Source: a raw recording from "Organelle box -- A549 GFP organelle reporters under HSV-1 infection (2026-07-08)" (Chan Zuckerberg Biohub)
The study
Live A549 human lung adenocarcinoma cells, each well carrying one GFP organelle marker (endoplasmic reticulum, mitochondria, peroxisome or another), are left uninfected or given mCherry-tagged herpes simplex virus 1 (HSV-1) at MOI 3 and imaged on a spinning-disk confocal.

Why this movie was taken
It is one field of well B1 (virus added), one of 32 infected fields (wells B1, C1) with this marker; 18 uninfected fields (wells A1, D1) are the control. The collection was made to follow organelles with and without infection; nobody chose this field for what it shows. Top left: GFP-SEC61B, endoplasmic reticulum, maximum projection that may not span the full cell depth. Top right: label-free phase, one plane. Bottom left: the virus's mCherry, which marks infected cells, one plane. Bottom right: Hoechst (DNA), one plane. Seven frames, at 0, 3, 6, 9, 12, 15 and 18 h after virus addition; 0.351 µm per pixel. Cells can move, divide or detach unseen between frames. Contrast is fixed, fluorescence is shown at gamma 0.7 and the brightest parts can saturate; bleaching, drift and focus are uncorrected. Fields of one well may overlap.

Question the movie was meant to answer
Do the ER reporter, cell shape, viral mCherry signal and DNA stain change over 18 h after virus addition, and if so when and in which cells?

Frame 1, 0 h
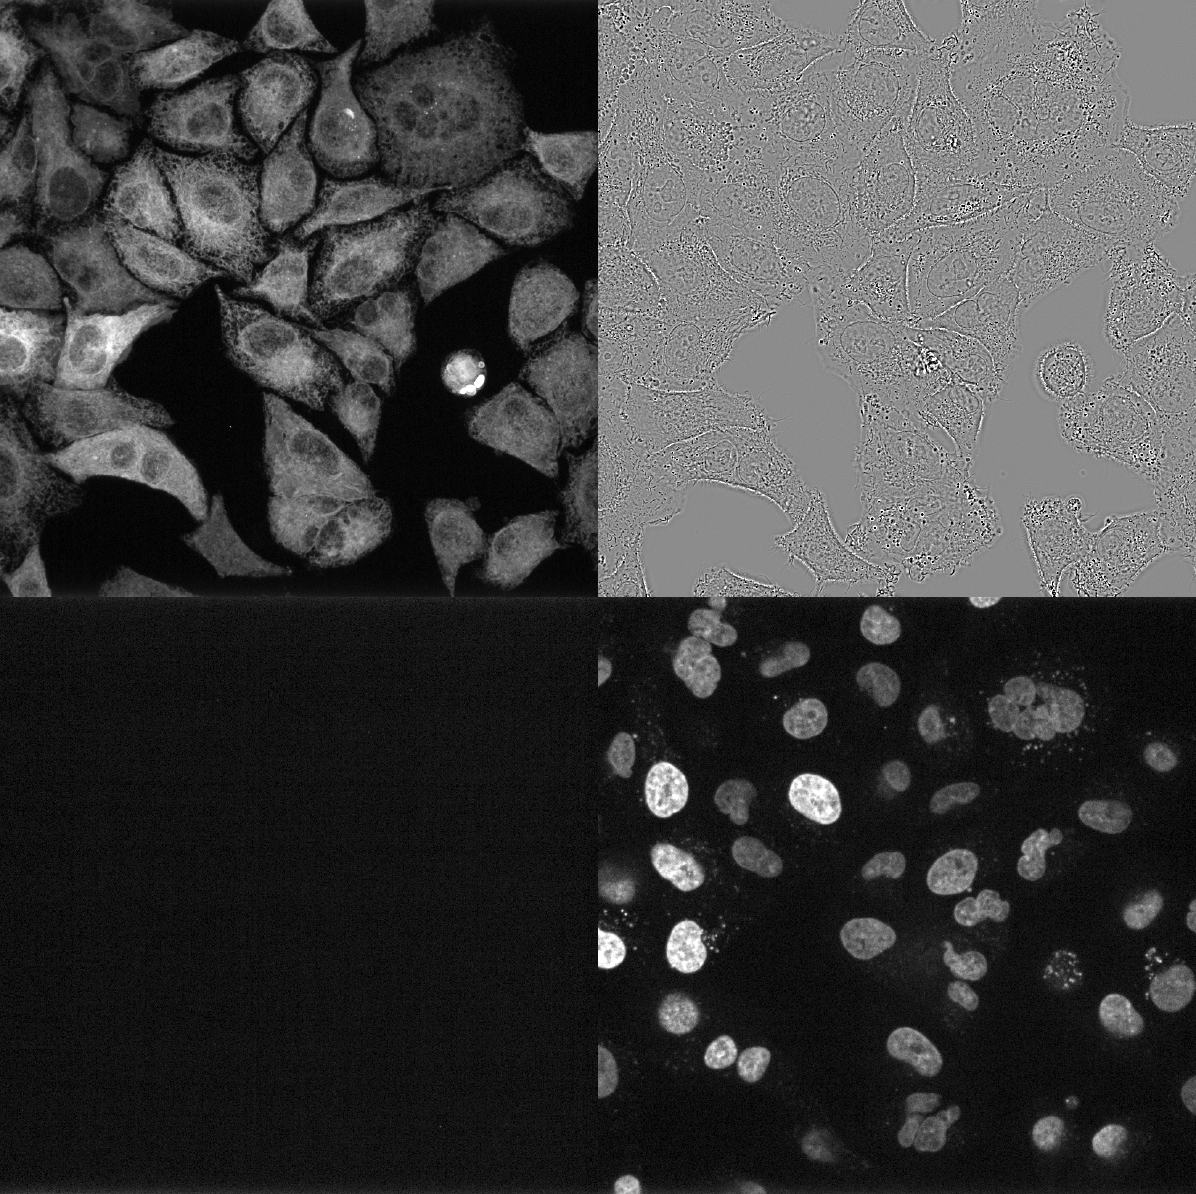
These A549 lung carcinoma cells are at the starting point of infection, with no detectable viral gene product: mCherry is at background in every cell, as expected before incoming genomes can be expressed. GFP-SEC61B, a subunit of the translocon through which new proteins enter the ER, marks a membrane network that is dense around the nucleus, continuous with its envelope and lacier toward the cell edge. HSV-1 will depend on both compartments: in other work, capsids deliver DNA through nuclear pores, viral genomes replicate in the nucleus, viral glycoproteins are made at the ER, and new capsids leave across the nuclear envelope. The experiment asks whether and when that programme alters ER, shape and chromatin.

Most cells are flat and spread, in a monolayer with open gaps, and have smooth-edged nuclei with textured chromatin and dark nucleoli. The population is already uneven: reporter level varies, several nuclei are lobed, and one giant cell holds a cluster of nuclei in a dim ER. Hoechst also varies severalfold, probably through dye uptake or efflux as well as DNA content. One isolated rounded cell, with clumped reporter and speckled Hoechst instead of a nucleus, is probably dying, too early to blame on the virus.

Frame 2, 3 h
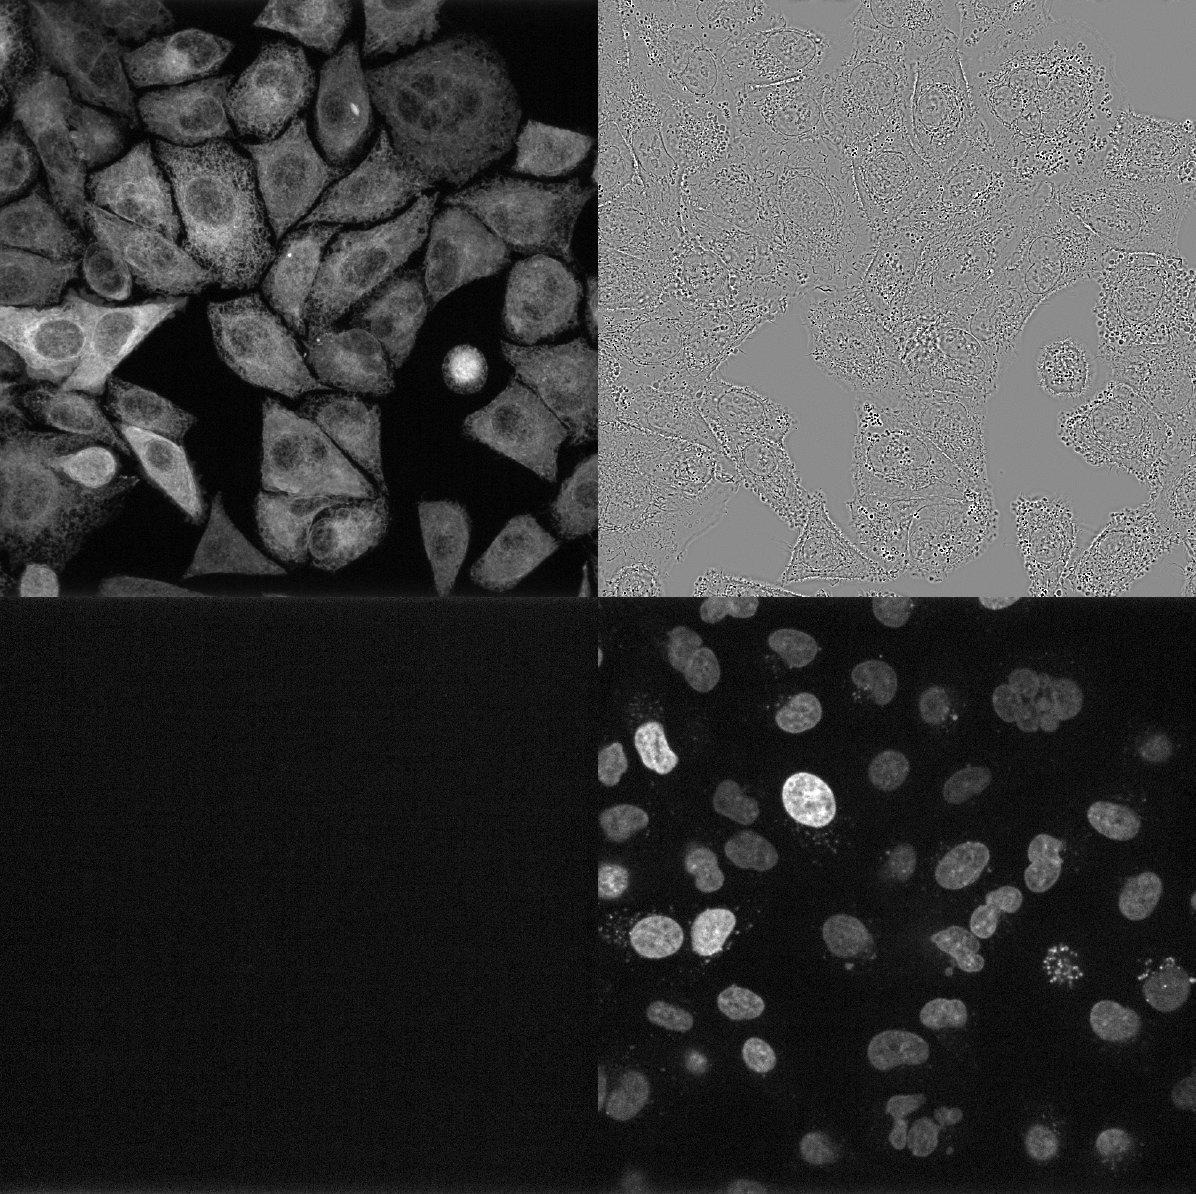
The cells still look like a healthy, motile A549 population, with no detectable sign of viral takeover. mCherry remains at background everywhere. This doesn't exclude infection: in other work HSV-1 genomes reach the nucleus and immediate-early genes start within the first hours, so the tagged product may simply not have built up yet.

The ER still surrounds each nucleus and thins to a lacy edge, and nuclei keep textured chromatin and dark nucleoli, without the displaced host chromatin expected around large replication compartments. Cells have slid past one another and changed shape. The reporter-bright binucleate cell near the open gap now appears as two separate cells, so it was probably a pair of late sisters. Just above, one cell with a round, granular nucleus seems replaced by two with smaller nuclei, probably a division between frames.

Phase-dense granules stand out more in several cells, including the giant one, perhaps through focus. Most nuclei have lost roughly a third of their Hoechst signal; nuclei in uninfected fields also dim, though less, so dye loss or bleaching probably explains much of it. The isolated rounded cell persists with speckled Hoechst, its reporter now more diffuse.

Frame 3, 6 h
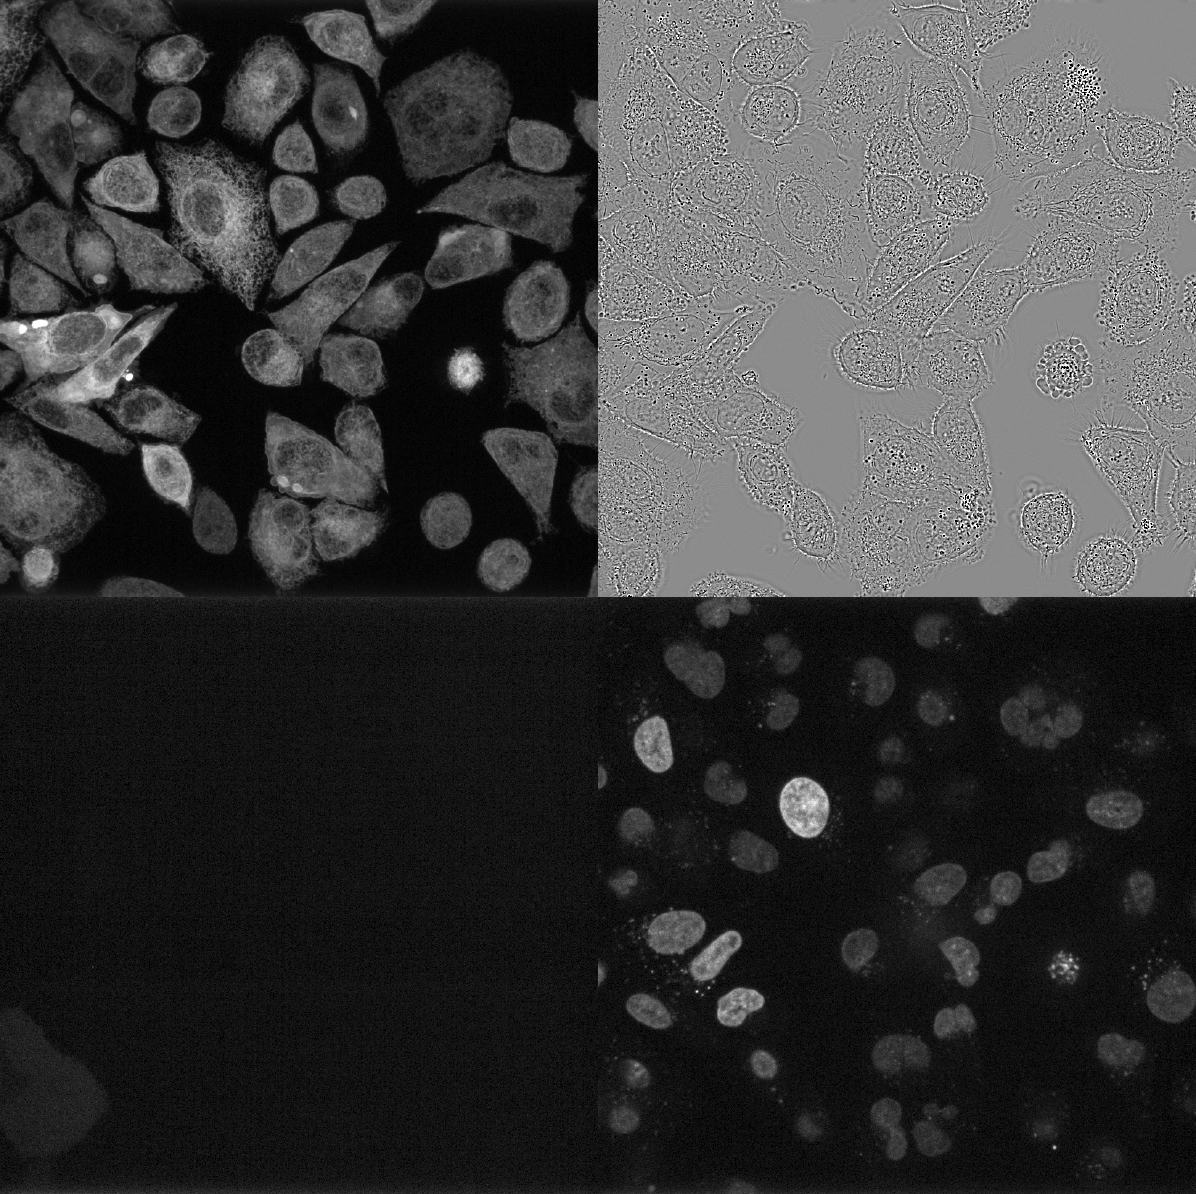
Many cells are now pulling in their edges, the first widespread change and probably an early cytopathic effect. Neighbours have separated, two spread cells near the lower edge are nearly spherical, and fine retraction fibres remain where cells withdrew; the cell-covered area has dropped from about 73% to 62%. Uninfected fields gain covered area over the same hours, so normal culture and repeated imaging don't explain the retreat, although a difference in how the wells were handled could still contribute. In other work, HSV-1 rounds cells and breaks their contacts (PMC10317221).

One large, still-spread cell at the lower left now carries faint mCherry throughout its body, the first clear viral product, and a small cell abutting it is just above background. Contraction and mCherry are therefore uncoupled: most shrunken cells remain at background, perhaps infected but not yet making enough tagged protein.

As cells thicken, their ER loses its lacy margin and packs closely around the nucleus, while one broad cell keeps an open network. Compact SEC61B-rich bodies appear in a few cells, including the reporter-bright pair, probably condensed membrane or aggregated reporter. Several nuclei look dim or blurred, partly because rounding lifts them from the Hoechst plane, so chromatin loss cannot be inferred.

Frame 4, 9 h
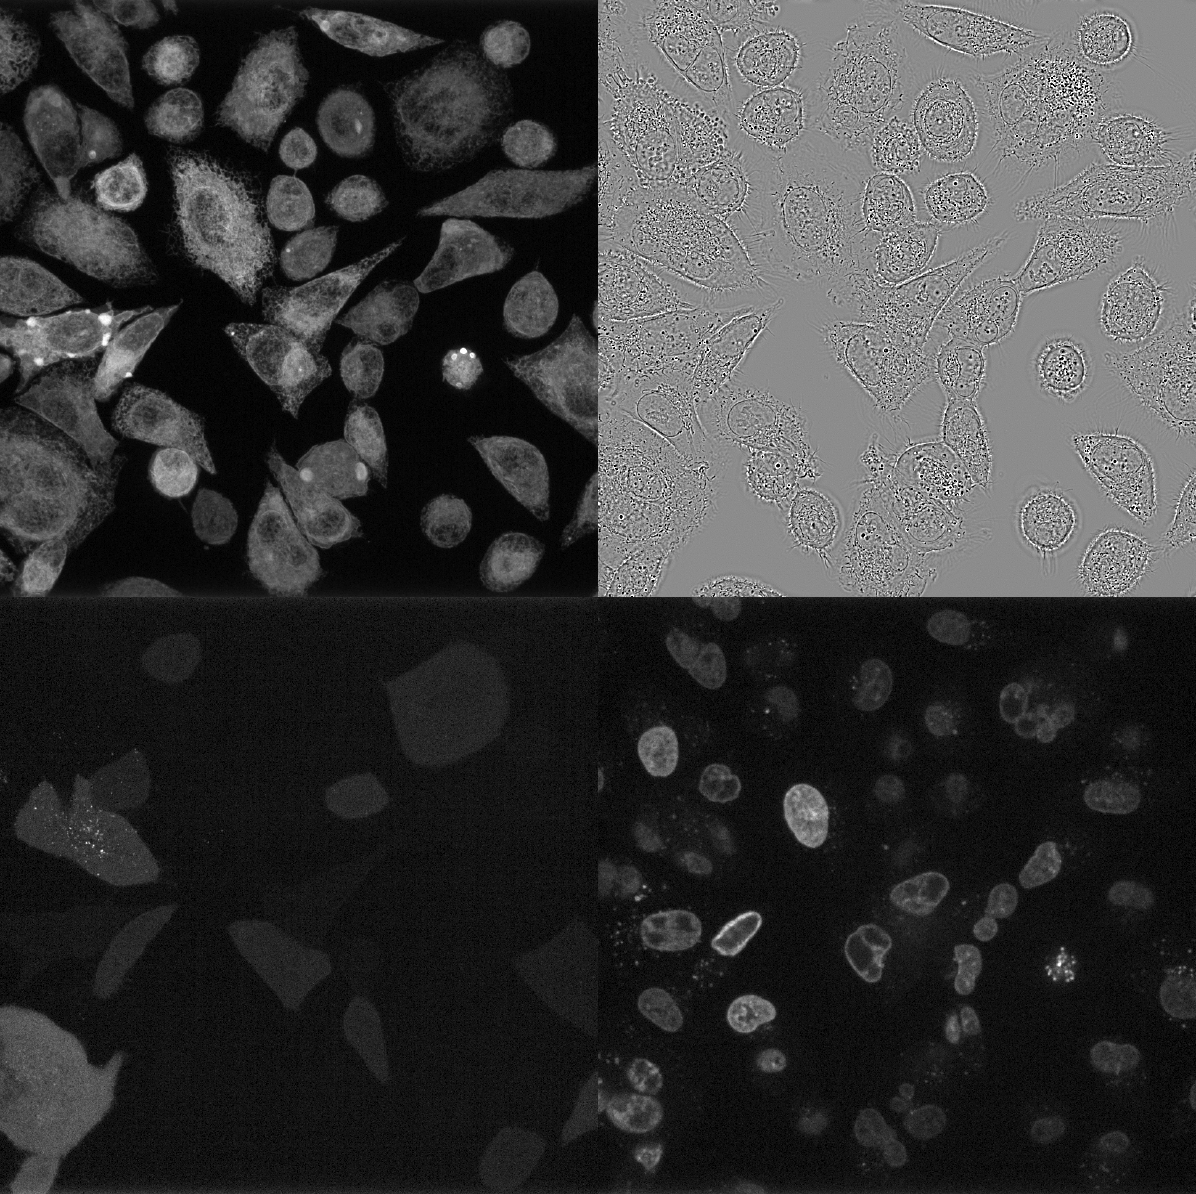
Viral expression is now spreading unevenly across the population: about thirteen cells clearly carry mCherry and a few more are barely above background. The lower-left cell, faint at 6 h, is by far the brightest together with the small cell abutting it. Staggered onset is typical; in other work it varies by more than 3 h between cells even after synchronised infection (PMC5671993), probably through differences in genome dose and events in the host nucleus. One broad cell on the left also holds mCherry puncta, possibly assembling viral structures or vesicles.

The nucleus is changing with it. In several positive cells, including the elongated member of the reporter-bright pair, the lower-left cell and the giant multinucleate cell, DNA now rims dark interiors. In other work, expanding HSV-1 replication compartments push host chromatin outward this way (PMC6832731). Remodelling doesn't wait for strong mCherry: a reticular cell beside the reporter-bright central cell has rims with barely detectable signal. The central cell itself remains mCherry-negative with textured chromatin.

The ER has not collapsed: positive cells still have reticular networks, while SEC61B-rich bodies also appear in a cell without detectable mCherry. The population has contracted further, to just over half the field. One cell rounded at 6 h has nevertheless re-spread and is now positive, so contraction is partly reversible in individual cells.

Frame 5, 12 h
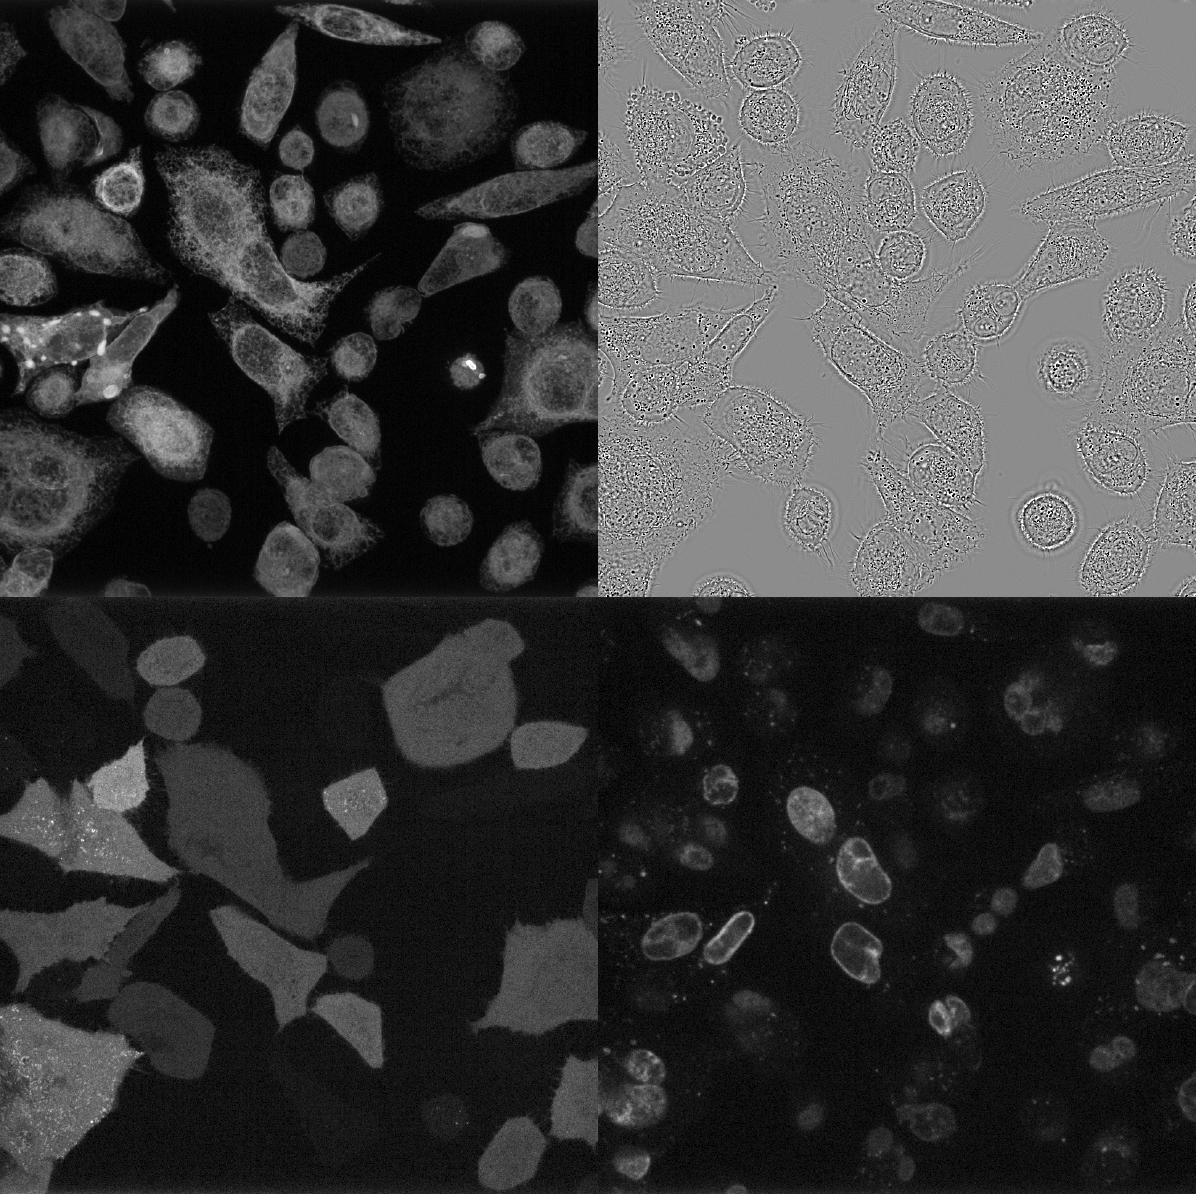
Viral gene expression now reaches about half the cells: more than twenty carry mCherry, and many already positive at 9 h are three to five times brighter. The steepest rise is in the small reporter-bright cell beside the broad left-hand cell, about elevenfold from faint to the brightest in the field, while the lower-left leader has gained only about half again. Puncta now stud that leader and a compact cell right of centre, both diffuse at 9 h, so they follow bulk accumulation there, probably as tagged product enters assemblies or vesicles.

The central cell and its neighbour, separate at 9 h with mCherry at background in one and barely detectable in the other, now share one outline, a continuous-looking ER and the same mCherry level with no step between them. Other touching cells show sharp steps, so these two have probably fused. Their nuclei still differ: the central one keeps textured chromatin, whereas the neighbour's has DNA rims around dark interiors, as does the elongated cell, also dim. Nuclear remodelling and mCherry level are therefore only loosely coupled.

Infected cells are often spread and angular with reticular ER, while many rounded cells remain negative, so rounding doesn't identify mCherry-positive cells. As a population change it still separates infected from uninfected fields, where cells keep spreading. SEC61B-rich bodies persist in the reporter-bright left cell, now clearly positive, but are lost from a nearly negative lower-centre cell, so they are neither permanent nor clearly virus-specific.

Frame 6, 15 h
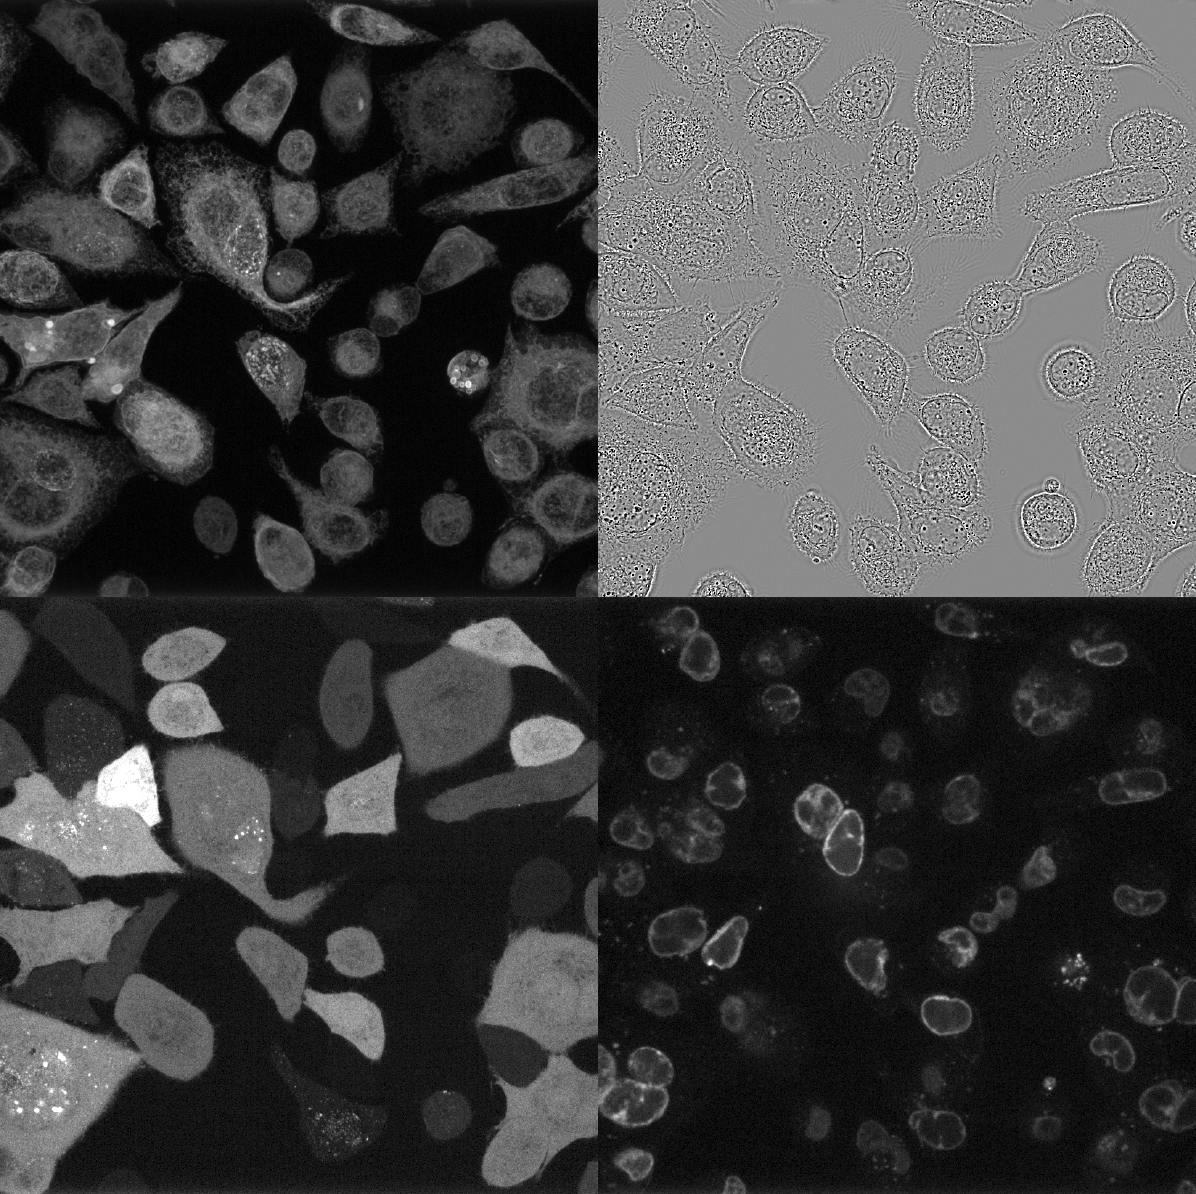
Infection is now established in most cells, and late-stage remodelling reaches ER and nucleus together. mCherry has risen almost everywhere, including cells faint or negative at 12 h; the small cell beside the broad left-hand cell saturates. Puncta in the giant lower-left cell have coarsened into foci inside its DNA-poor nuclear interiors, and similar foci newly mark the neighbour's nucleus in the central pair. Both signals come from single planes, so these are probably intranuclear concentrations of tagged product, perhaps at replication or assembly sites. A different pattern appears in a very dim cell at lower centre: many fine puncta, absent at 12 h, with little bulk signal, perhaps endosomes or particles received from neighbours. Its DNA is rimmed too, so its infection is advanced despite the weak mCherry.

SEC61B granules now stud the nuclear region of the overlapping central neighbour and of the cell just below, which has contracted, and more finely the broad left cell and lower-left leader. The mCherry of the cell below stays diffuse, so these aren't simply mCherry bodies; folded nuclear envelope or fragmented ER is possible. The central cell's chromatin, textured at 12 h, is now patchier and rimmed, and DNA rims have spread to many positive cells, consistent with enlarging replication compartments. Several infected cells nevertheless remain spread.

